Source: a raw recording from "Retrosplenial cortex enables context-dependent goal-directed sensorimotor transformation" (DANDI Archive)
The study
Thirsty head-fixed mice learn to lick for water within 1 s of a brief single-whisker deflection, but only while one of two background noises plays (they alternate every 20 trials); licking after a tone is always rewarded. The authors ask how context changes cortical activity between sensation and movement.

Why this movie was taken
One of many task recordings, not chosen for what it shows. Awake mouse PB178, left dorsal cortex through the cleared skull, widefield; single cells are not resolved. jRGECO1a (line inferred): brighter means more population calcium, but blood volume also alters brightness. One grey dF/F panel, each pixel's 25th percentile subtracted, black -2.7%, white +12.1%; no haemodynamic, motion or bleaching correction. Anterior right, lateral up, midline along the bottom; the top right corner is outside the brain and can flicker. 200 frames, 0.15 s each (15 raw frames averaged), 0-29.85 s; pixels 27.8 µm, enlarged 2x. Events: 2.9 s whisker, brown noise (rewarded), first lick ~3.3 s, water; 12.7 s whisker, pink noise (not rewarded), first lick ~13.0 s, no water; 20.4 s no-stimulus trial, no lick response. Other movements are not listed.

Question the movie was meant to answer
Does cortical brightness change around the whisker deflections, licks and no-stimulus trial, where and when, and does it differ between contexts?

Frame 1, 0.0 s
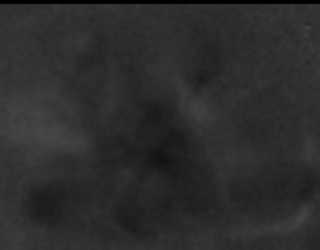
The left dorsal cortex is in a quiet, low-activity state about 3 s before the first whisker deflection. Visual areas lie posteriorly, retrosplenial cortex along the posterior midline, somatosensory cortex (including whisker barrel cortex) more laterally, and motor areas anteriorly. In mice generally, a whisker deflection reaches barrel cortex through brainstem and thalamus within tens of milliseconds, then spreads to secondary somatosensory and whisker motor cortex; licking engages tongue and jaw motor areas together with widespread movement-related activity. Here the mouse must combine the same touch with the background noise to decide whether licking will pay, so the experiment asks where context alters that path. jRGECO1a reports summed calcium from many cell bodies and processes, and at 0.15 s per frame the fast sensory relay will be largely blended together.

Most of the cortex now sits close to its own 25th-percentile level, with no strong focus of activity. Central, probably limb-related sensorimotor cortex and a posteromedial patch lie slightly below that level, while a posterior band and a small central-anterior patch are slightly above it. These weak differences probably reflect spontaneous fluctuations. The curved anterior band near the midline could be vascular, since blood volume is uncorrected.

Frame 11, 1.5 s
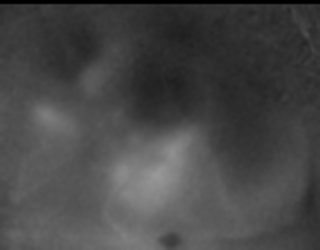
Before any listed stimulus, the cortex passes from a quiet state through a brief regional trough into broad activation, so this is ongoing or movement-related activity, not touch processing. Posterior, probably visual-parietal, populations rise first. Between 0.8 and 1.1 s, lateral-central and anterior sensorimotor cortex then falls below -2.7%, with partial recovery already under way at 1.2 s. A synchronised pause in firing could contribute, since calcium falls when inputs and spikes stop. The size and speed of the drop also allow for motion or shading, and it seems fast for blood volume alone.

By 1.5 s the trough has largely filled and medial-central cortex, probably limb sensorimotor, is strongly active, with weaker rises posteriorly and along the midline. More lateral cortex stays low. An unlisted body movement probably drives this, though rebound after a pause is possible. Newly sharp vessel-like lines suggest some brain motion, so not every brightness change is calcium. The coming whisker response will therefore start from an unsettled baseline.

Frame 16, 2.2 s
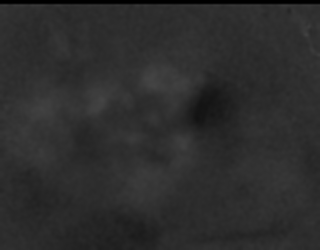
The burst of sensorimotor activity ends before the whisker is touched, returning most of the cortex to a low, nearly uniform state. Medial-central cortex, probably limb and trunk sensorimotor, stays strongly active to about 1.8 s. In that frame lateral-central cortex at the expected whisker barrel position also climbs to about +4%, ahead of a more anterior zone that stays low. Whisking or other facial movement late in the same episode could recruit barrel cortex this way, with no listed touch. The whole active territory then fades within about 0.4 s, plausibly as firing stops, calcium is cleared and the indicator unbinds. The vessel-like lines fade too, consistent with an unlisted movement ending.

As the rest settles, a compact patch in central-anterior, probably orofacial somatosensory, cortex falls below baseline from about 2.0 s and deepens by 2.2 s. Local suppression of firing is one possibility; blood volume could contribute, though the patch lies beside the strongest activation rather than on it. The baseline now looks calmer than the last note predicted, except around this patch.

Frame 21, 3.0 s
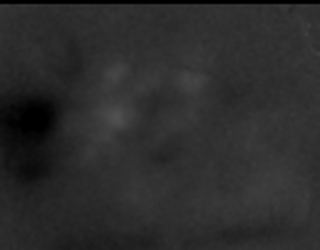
Just after the deflection, whisker cortex answers the touch. At 3.0 s two neighbouring lateral foci brighten together, at the expected positions of primary (barrel) and secondary whisker somatosensory cortex, by about 2.5% and 2% in one 0.15 s step while most of the cortex changes by only about 0.4%. Earlier foci at 2.4-2.6 s lay mainly farther posterolaterally, probably in auditory cortex, and did not form this pair. In trained mice a brief deflection of one whisker evokes exactly these two focal responses (PMC8285666). A touch response is therefore the likely reading, though this is a single trial. No broad lick-like activation is visible yet.

Before touch, posterior, probably visual, cortex had already fallen into a deep local trough, so touch cannot have started it. The dip first borders the posteromedial cortex at 2.4 s, gathers posteriorly and passes below -2.7% by 2.9 s; its edges are already recovering at 3.0 s. Meanwhile the anterior patch refills by about 2.7 s. Low activity in different places at different times suits local pauses in population firing better than uniform shading or a shift of the whole brain, though motion and blood volume remain possible.

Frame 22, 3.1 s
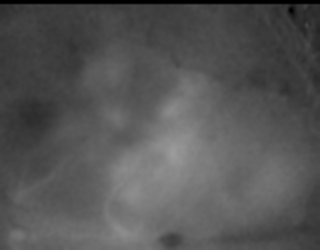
Within one 0.15 s step, much of the dorsal cortex switches from near baseline to broad activation, about a quarter-second after the whisker touch and just before or around the first lick. Medial-central, probably limb and trunk sensorimotor, populations rise most, by about 5%. Activity also extends along a strip into more lateral somatosensory cortex and into anteromedial, probably motor, cortex. The whisker foci that brightened at 3.0 s gain far less, so this is a second, wider response rather than a growing barrel response.

Preparation and launch of the lick, with accompanying body movement, probably drive it: the medial-central emphasis resembles the unlisted episode at 1.5 s. Touch-evoked spread and reward-context signals may contribute but cannot be separated here. The posterior trough is filling, though still lower than its surroundings. Blood volume normally rises too slowly to explain this jump, but vessel-like lines have reappeared, so brain motion may contribute to part of it.

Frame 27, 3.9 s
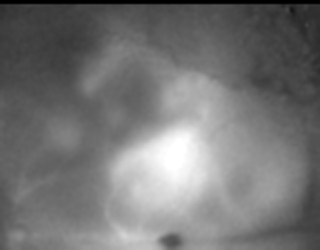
Licking and water delivery now coincide with strong recruitment of medial-central, probably forelimb, hindlimb and trunk sensorimotor cortex. This territory climbs through the first lick at about 3.3 s, then accelerates after 3.5 s until its core exceeds +12.1% at 3.9 s. Sustained firing from limb and postural movements during licking, with sensory feedback, probably makes calcium accumulate faster than it clears. Reward or arousal may add to it.

Anterolateral cortex, probably orofacial somatosensory, rises earlier and nearly levels off by 3.5 s, while anteromedial motor cortex rises moderately. The posterior trough gives way to a neighbouring, probably visual, focus that peaks near 3.3-3.5 s and then weakens. A narrow lateral strip strengthens from 3.5 s, near secondary whisker somatosensory cortex. The local low spot lies in front of the barrel focus that answered the touch; that barrel site itself stays at about +2 to +4%. After its initial step it gains little of its own, so the touch response is short while the movement-related rise goes on elsewhere. These distinct time courses argue against uniform shading, though blood volume could now contribute.

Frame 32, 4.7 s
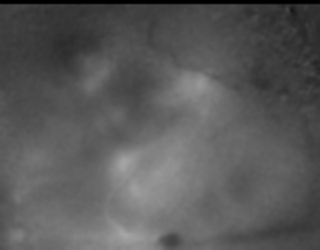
The strong drive to medial-central sensorimotor cortex shuts off after about 3.9 s. Its core falls from above +12.1% to roughly +6% by 4.7 s, with most of the loss before 4.3 s and a slower decline afterward. Population firing probably drops sharply while residual calcium is cleared and unbinds from jRGECO1a, as if a burst of limb or postural movement has ended. Blood arriving about a second after activation could absorb light and hasten the fall.

The decline is uneven. Anteromedial motor cortex and the posterior, probably visual, focus fade with the core, but part of anterolateral, probably orofacial, cortex remains active as a compact focus, which continued licking or drinking could sustain. The lateral strip also outlasts the core, though weakened. At the posterior edge of the medial-central territory, perhaps trunk somatosensory or parietal cortex, a small focus stands out from 4.5 s, suggesting that some local populations keep firing or are briefly re-engaged.

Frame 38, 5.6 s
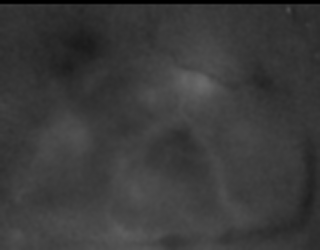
Medial-central sensorimotor cortex is briefly re-engaged, then shuts down, leaving the dorsal cortex near its quiet level. As the posterior-edge focus seen at 4.7 s weakens, a separate focus just medial to it climbs to about +8% at 5.0 s, and a third emerges at the territory's anterolateral edge. These foci stay in place and trade strength, which suits neighbouring body-part populations, perhaps trunk, hindlimb and forelimb, firing in turn during a second, smaller movement. This supports the re-engagement suggested earlier over lingering calcium.

The territory loses more than half of its signal between 5.0 and 5.3 s. This fits firing that stops abruptly: single-cell half-decay for this indicator is about 0.11-0.18 s in Thy1 lines and 0.39 s after viral expression (PMC6181368). By 5.6 s the anterolateral-edge focus has given way to a local trough, recalling the dip after the first movement episode.

The lateral strip fades by about 5.3 s, while anterolateral, probably orofacial, cortex declines more slowly and remains the strongest focus, plausibly from residual licking or swallowing.

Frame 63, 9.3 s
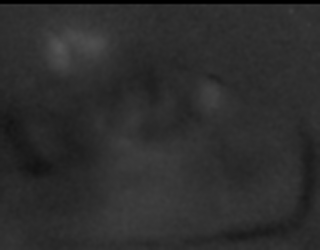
With no listed event in this interval, the cortex keeps generating regional episodes, so quiet at 5.6 s was only a pause. The anterolateral, probably orofacial, focus has ended by 6.2 s, plausibly as residual licking stops. Whisker barrel cortex then activates, joined by broad posterior, probably visual, cortex by 6.5 s and by renewed orofacial activity of about +3% at 6.9 s. Spontaneous whisking and facial movement, or an arousal change, could drive them.

Posterior cortex then swings instead of simply pausing: it drops to about -2.6% at 7.1 s, rebounds to about +1% at 7.2 s, drops again at 7.4 s and is deepest near -2.7% at 7.8-8.0 s. Retrosplenial cortex follows the first swing weakly, while somatosensory cortex stays active across a sharp border until about 7.5 s, so this is not a whole-field artefact. Awake mice show spontaneous bouts of about 5 Hz in visual cortex, with similar activity in retrosplenial cortex (PMC12894671); 0.15 s frames cannot fix the rhythm here.

Medial-central sensorimotor cortex next rises to about +5% at 8.2 s and is nearly quiet by 8.7 s, probably a small, brief movement. By 9.3 s the posterolateral cortex, a trough at 8.7 s, holds two weak foci. The anteromedial rim turns bright, then dark again, suggesting vascular change or motion.

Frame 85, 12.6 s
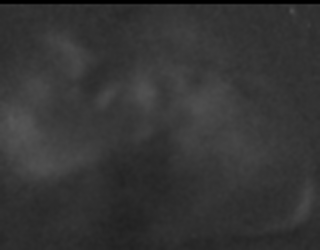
A posterolateral population, probably auditory or lateral association cortex, fires through a sustained spontaneous episode after the weak pair of foci at 9.3 s. The pair strengthens to about +4% by 9.5 s, while medial-central cortex rises briefly to about +2.5%, and becomes one compact focus peaking near +5% at 9.8 s. It ebbs to about +2% by 10.7 s, then recovers to about +3% by 10.9 s while cortex just anteromedial to it falls below baseline. That opposition points to local activity, probably renewed firing, rather than whole-brain shading. By 11.6 s the focus is largely spent.

Central-anterior, probably orofacial, sensorimotor cortex rises weakly around 10.2-10.4 s and subsides by 10.9 s. At 12.0 s, central cortex just behind it drops into a compact trough near -2.5%, which has refilled by 12.6 s. A brief local pause in firing could do this; motion or blood absorption cannot be excluded.

At 12.6 s, just before the second deflection, posterior, probably visual, and anterior sensorimotor populations are mildly raised while medial-central cortex is low, perhaps reflecting arousal or small movements. The baseline is again uneven, so the response to touch has to be judged against the moment just before it.

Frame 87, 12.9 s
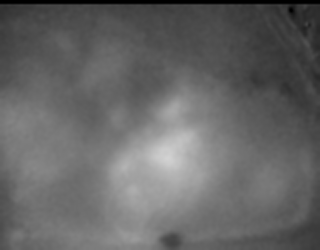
The second whisker touch evokes a focal response in whisker cortex before the cortex goes into broad activation. At 12.8 s the same two sites as at 3.0 s brighten together, probably barrel and secondary somatosensory cortex, by about 3.3% and 2.4% while most of the cortex rises by about 1%. Above that general rise, both sites respond about as much as they did to the rewarded-context touch, so this pair of trials gives no sign that pink noise suppresses the first cortical response. A diagonal anterior sensorimotor band also begins to rise at 12.8 s.

One frame later, medial-central, probably limb and trunk sensorimotor, cortex jumps from about +2% to over +9% at its peak, with smaller rises in posterior, probably visual, and frontal motor cortex. This resembles the 3.1 s pattern but climbs more steeply, although pink noise signals no reward. Preparation of the unrewarded lick (~13.0 s) and accompanying body movement probably drive it in both contexts. Sharp streaks at the anterolateral edge and a new dark midline spot suggest motion contributes.

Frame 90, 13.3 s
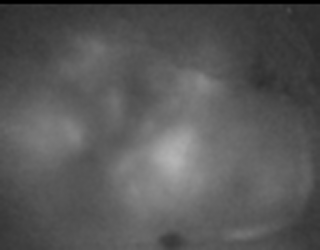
Sensorimotor recruitment around the unrewarded lick peaks and starts to shut down within about 0.3 s. Medial-central, probably limb and trunk, cortex climbs from over +9% to about +11% at 13.1 s, just after the first lick, then falls to about +7.5% by 13.3 s. After the first whisker touch it was still climbing a second later, with water available. A shorter lick bout or smaller body movement without water could explain the difference, but one trial per context cannot separate reward, context and movement. The fall is no faster than calcium clearance and jRGECO1a decay allow once firing drops.

Other populations follow different courses. Activity in anterolateral, probably orofacial, cortex shifts outward and leaves a small edge focus, plausibly from mouth or tongue feedback. Posterior, probably visual, cortex condenses into a patch that outlasts its surroundings, and frontal motor cortex fades after 13.2 s. The barrel site that answered the touch stays near +3 to +3.5%, but its surroundings have risen as much or more, so its own touch response no longer stands out; cortex just in front of it stays relatively low.

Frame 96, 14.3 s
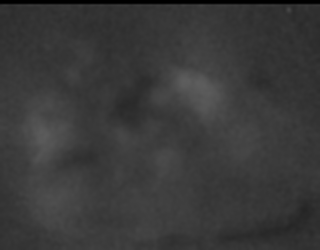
The cortex shuts down after the unrewarded lick, but its populations do so at different rates. Medial-central, probably limb and trunk, cortex falls from about +7.5% to +4% by 13.8 s and is near +1.5% by 14.3 s, as frontal motor cortex returns to quiet. Population firing has probably stopped, leaving calcium to clear. After the rewarded lick this territory was still about +6% at 4.7 s, a similar delay after touch, so recruitment here is shorter, plausibly because there was no water to drink.

Posterior, probably visual, cortex holds its level until about 13.7 s, then fades more slowly and exceeds the core by 14.0 s. The anterolateral, probably orofacial, focus also persists and broadens posteromedially by 14.3 s. Its persistence without water shows that drinking is not required, though dry licking or other facial movement could sustain it.

Lateral-central cortex, perhaps barrel cortex, settles into a local trough near its resting level from 14.0 s. The anteromedial rim turns dark again, suggesting vascular change or motion.

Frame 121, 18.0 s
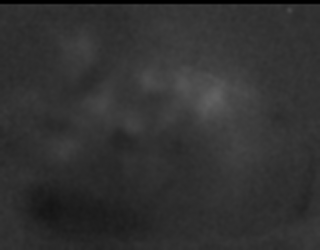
With no listed event, the cortex drops the large sensorimotor bursts but keeps cycling through weak regional activity, mostly within about -2% to +3%. Medial-central, probably limb and trunk, cortex stays low, suggesting no large body movement.

At 14.8 s a sharp trough forms along the medial side of posterior, probably visual, cortex. By 15.5 s visual cortex is broadly active, while the low zone lies more medially, perhaps in retrosplenial cortex. Lateral-central, perhaps barrel, cortex then becomes a trough at 16.2 s. By 16.8 s low activity lies farther posteriorly, beside a newly active lateral-central focus. Such changing neighbours suit alternating local firing and pauses, as in quiet wakefulness, better than uniform shading; blood volume may contribute.

The anterolateral, probably orofacial, focus weakens, returns by 15.5 s, disappears, and rebuilds to about +3% by 18.0 s. This recurrence weakens my earlier reading of it as residual licking; facial movement, unlisted licks or spontaneous activity could all drive it.

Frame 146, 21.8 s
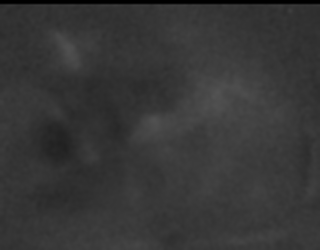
Limb and trunk sensorimotor cortex re-engages twice without whisker touch or a listed lick, ending the lull at 18.0 s. After a weak rise at 18.6 s, the medial-central territory reaches about +6% by 19.2 s, with weaker activity in posterolateral and posterior, probably visual, cortex, and is nearly quiet by 19.8 s. This first burst precedes the no-stimulus trial, so an unlisted body movement is likely.

The second episode also starts just before that trial: the territory jumps to about +4% in the 0.15 s leading up to 20.4 s. It reaches about +5% at 20.4 s, dips at 20.7 s and returns to about +5.5% at 20.9 s, with its strongest focus farther posterior than before. Ongoing movement that happened to overlap the trial is therefore more likely than a response to it; a different body-part mix could explain the posterior emphasis. It fades after 21.0 s, leaving a small central focus at 21.3 s and a posterolateral streak and posterior trough by 21.8 s.

Medial-central recruitment therefore does not require touch or a listed lick, strengthening the movement reading of the earlier responses, although both were larger. A dark midline spot outlasts the first burst, suggesting a vascular or motion contribution.

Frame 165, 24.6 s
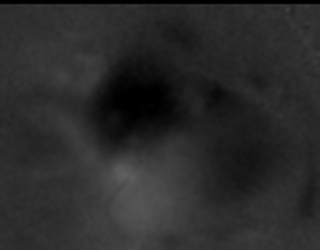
The cortex produces a strong spontaneous sequence more than 2 s after the no-stimulus trial began, with no listed touch or lick. Central-anterior sensorimotor cortex rises weakly by 22.6 s, then posterior, probably visual and retrosplenial, populations fire together to about +6% at 23.1 s and fade by 23.7 s. An arousal change or unlisted movement could recruit them.

At 24.1 s lateral-central cortex, probably the anterior barrel or nose region just in front of the touch-responsive site, reaches about +5% while central and anteromedial sensorimotor cortex drops below -2.7%. By 24.6 s that lateral-central focus has itself fallen below -2.7%, and medial-central cortex has refilled to about +2%. Low activity thus shifts posterolaterally, and adjacent areas change in opposite directions, probably as populations fire and then pause in succession, as in slow waves of quiet wakefulness.

The trough at 0.8-1.1 s followed a similar pattern, which makes shading a weaker explanation for it. The drop is steep, but a sudden stop in firing could produce it if this indicator decays as fast as in Thy1 lines (half-decay 0.11-0.18 s in single cells, PMC6181368). The anteromedial rim changes too, so motion or blood may contribute.

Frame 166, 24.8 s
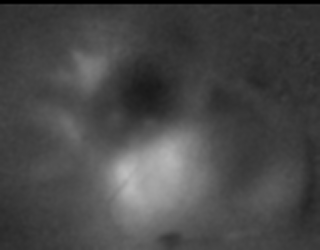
Limb and trunk sensorimotor cortex switches on abruptly, with no listed touch or lick. Within one 0.15 s step the medial-central territory climbs from about +2% to about +7%, strongest at its posterior edge and anterolateral shoulder. A sudden synchronous rise in firing, probably from an unlisted body movement, fits best; rebound after the preceding pause could help. The jump rivals those at 3.1 and 12.9 s, so a step this steep does not itself identify touch, licking or context.

Lateral-central, perhaps barrel, cortex is already refilling, though its core stays near -1%. This trough followed by medial-central activation repeats the order seen from 0.8 to 1.5 s, suggesting a recurring cortical sequence. Posterolateral association and posterior, probably visual, cortex gain weaker foci, while anteromedial motor cortex rises slightly.

A vessel-like line divides the posterior-edge focus, so its halves may be one population. The dark midline spot returns, as at 12.9 s and after the 19.2 s burst, so motion may contribute.

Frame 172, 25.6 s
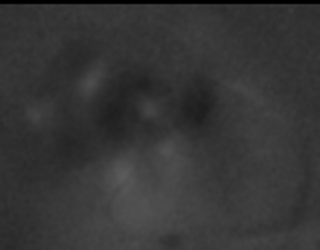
Limb and trunk sensorimotor cortex switches off almost as abruptly as it switched on. The medial-central territory holds near +7% until 24.9 s, loses over half of that by 25.4 s, then settles more slowly to about +2%. A sharp drop in firing followed by residual calcium clearance fits, as when a brief movement ends, although motion or delayed blood absorption could speed the fall. The burst is briefer than either lick-related one, but the spontaneous episodes at 19.2 and 20.4 s stayed raised about as long as the one around the unrewarded lick, so duration does not separate licking from other movement. The posterior-edge halves fade together, consistent with one population under a vessel.

Lateral-central, perhaps barrel, cortex largely refills by 25.1 s, but low activity then extends medially and anteriorly. By 25.5 s a small focus separates two troughs of about -1%, weakening by 25.6 s. Neighbouring populations are probably still pausing and firing in alternation. The posterolateral focus shrinks more slowly than the core, while anteromedial motor cortex is quiet by 25.2 s.

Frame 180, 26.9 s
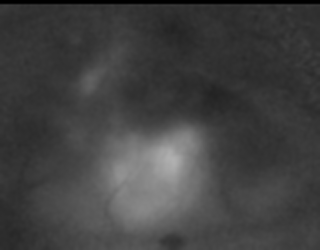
Limb and trunk sensorimotor cortex passes through a quiet phase and then re-engages, again with no listed touch or lick. The residual medial-central signal fades to near 0% by 26.4 s, while low activity spreads from the two lateral-central troughs until much of central and posterolateral cortex lies near or below baseline. A weak focus between the troughs comes and goes, so neighbouring populations probably do not pause in unison.

By 26.7 s the medial-central territory has risen to about +3%, and by 26.9 s to +7.5% at its anterolateral part, perhaps forelimb cortex. The 24.8 s burst also favoured the posterior edge, so body-part involvement may differ. The posterolateral focus returns weakly, and lateral-central cortex stays low across a sharp border.

The preceding low reaches only about -1%, far shallower than the troughs before the bursts at 1.5, 8.1 and 24.8 s, and the episode at 20.3 s had no trough before it. A deep pause is therefore not needed to start such a burst. Fine anterolateral streaks and a darker midline spot, as at 12.9 s, favour an unlisted movement, with some motion artefact.

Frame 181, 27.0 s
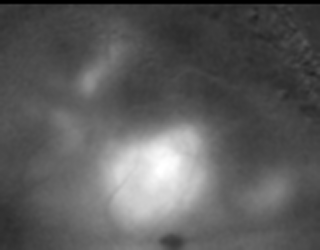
Limb and trunk sensorimotor cortex keeps accelerating, and within one 0.15 s step the re-engagement becomes one of the largest bursts in the movie, with no listed touch or lick. The medial-central core climbs from about +7.5% to near +12%, still strongest in its central-anterolateral part, perhaps forelimb cortex, while the more medial populations rise from about +5% to +9%. Population firing is probably still high, so calcium builds faster than it clears, as during a vigorous unlisted body movement.

Anteromedial, probably frontal motor, cortex now forms a distinct focus of about +4.5%, and the posterolateral streak roughly doubles to +5%, so motor and association populations join in. Lateral-central, perhaps barrel, cortex gains only about 1%, which argues against whole-field brightening. Stronger anterolateral streaks suggest motion contributes.

This burst matches the peaks of both touch-lick responses, so amplitude alone does not identify licking or context.

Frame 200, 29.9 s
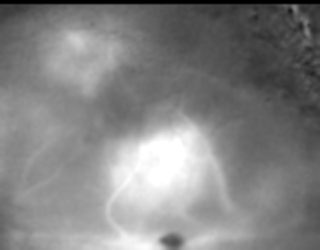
Limb and trunk sensorimotor cortex stays strongly engaged for about 3 s, with no listed touch or lick. The medial-central core exceeds +12.1% at 27.2-27.5 s and again near 28.0 s, dims to about +9-10% by 28.5 s as frontal motor cortex fades, then passes +12.1% once more from 29.1 s and broadens. Repeated firing during a prolonged body movement fits best, and this outlasts either lick-related response.

Posterior, probably visual, cortex joins abruptly, climbing from about +1% at 28.5 s to about +8% at 29.0 s and peaking near +9% at 29.1 s. Its sharp border with still-low lateral-central, probably whisker barrel, cortex favours regional recruitment, perhaps by arousal. By 29.9 s posterior activity has eased to about +6%, while a posterolateral, probably auditory or association, patch has jumped to about +8%. Whisker motor and retrosplenial cortex also rise by about 2.5% in these last two frames.

Vessels crossing the active territory turn from dark to bright by 29.4 s, and the midline brightens too. Arousal-linked constriction, which would reduce light absorption by blood, or a focus shift could do this, so some late, widespread brightening is probably not calcium.

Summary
In mice generally, deflection of one whisker evokes focal responses in primary (barrel) and secondary whisker cortex, followed by wider activity (PMC8285666). In this movie both touches brighten that pair of sites, at 3.0 and 12.8 s. Population calcium is otherwise dominated by repeated bursts in medial-central, probably limb and trunk, cortex. One precedes any listed event (1.5 s). Others begin around the rewarded lick (3.1 s, core above +12.1% at 3.9 s) and the unrewarded lick (12.9 s, about +11% at 13.1 s). The rewarded response was largely over by 5.6 s, after a brief re-engagement at 5.0 s; the unrewarded one was near +1.5% by 14.3 s.

Between bursts, posterior, lateral-central and orofacial areas rise and fall in changing combinations, and posterior cortex swings rapidly at 7.1-8.0 s. Further bursts, with no listed touch or lick, come at 8.2, 19.2, 20.3, 24.8 and 27.0 s; the last exceeds +12.1% by 27.2 s and again from 29.1 s. Unlisted movement and arousal probably drive most of these. Late brightening may include motion or blood signals.

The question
Partly answered. Touch: barrel and secondary whisker cortex rise together by about 2% and 1.5% above the general change within one or two frames of each deflection, with similar size in both contexts. These are the two strongest paired steps at these sites in the clip. The same mouse shows the pair after deflections without licking, with no sustained medial-central rise, and a tdTomato control does not show it. Lick: medial-central cortex rises most (3.1-3.9 and 12.9-13.1 s), with orofacial and frontal motor involvement. The rewarded response was larger and longer, but one trial per context cannot separate context from water, licking or movement. No-stimulus trial: the +5% episode around 20.4 s began just before it, so no trial response is shown. Unlisted bursts as large (27.2, 29.4 s) show that neither amplitude nor duration identifies licking or context.

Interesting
1. Deep troughs preceded medial-central bursts at 0.8-1.5, 7.4-8.2 and 24.3-24.8 s, but bursts at 20.3 and 26.7 s had little or none, and other recordings are equally mixed. Cortex may sometimes pause and then activate during arousal transitions, or movement may follow by chance. Interior troughs this deep are absent from the one tdTomato control viewed, which favours neural pauses over blood or motion. Confidence is low for the link, moderate for a neural origin. Many sessions with pupil and body video, electrophysiology and reflectance would test this.

2. Body-sensorimotor bursts of similar height differed elsewhere: at 3.9 s orofacial and frontal motor cortex stood at about +6-7%, but at 27.2 s, with the core equally high, only at about +2-4%, apart from a small frontal focus near +5%. The areas recruited may reveal the behaviour better than peak height. Confidence is moderate for the difference, low for its cause. A movement-based model, tested on held-out trials, could check it.

3. Vessels over active cortex, dark at 28.5 s, were bright by 29.4 s and remained so at 29.9 s. Vessels also change from dark to bright in the tdTomato control, so this need not be calcium. Arousal-linked constriction, focus shift or motion could cause it. Confidence in a vascular cause is low. Reflectance imaging with pupil tracking and vessel-diameter measurement would separate these.

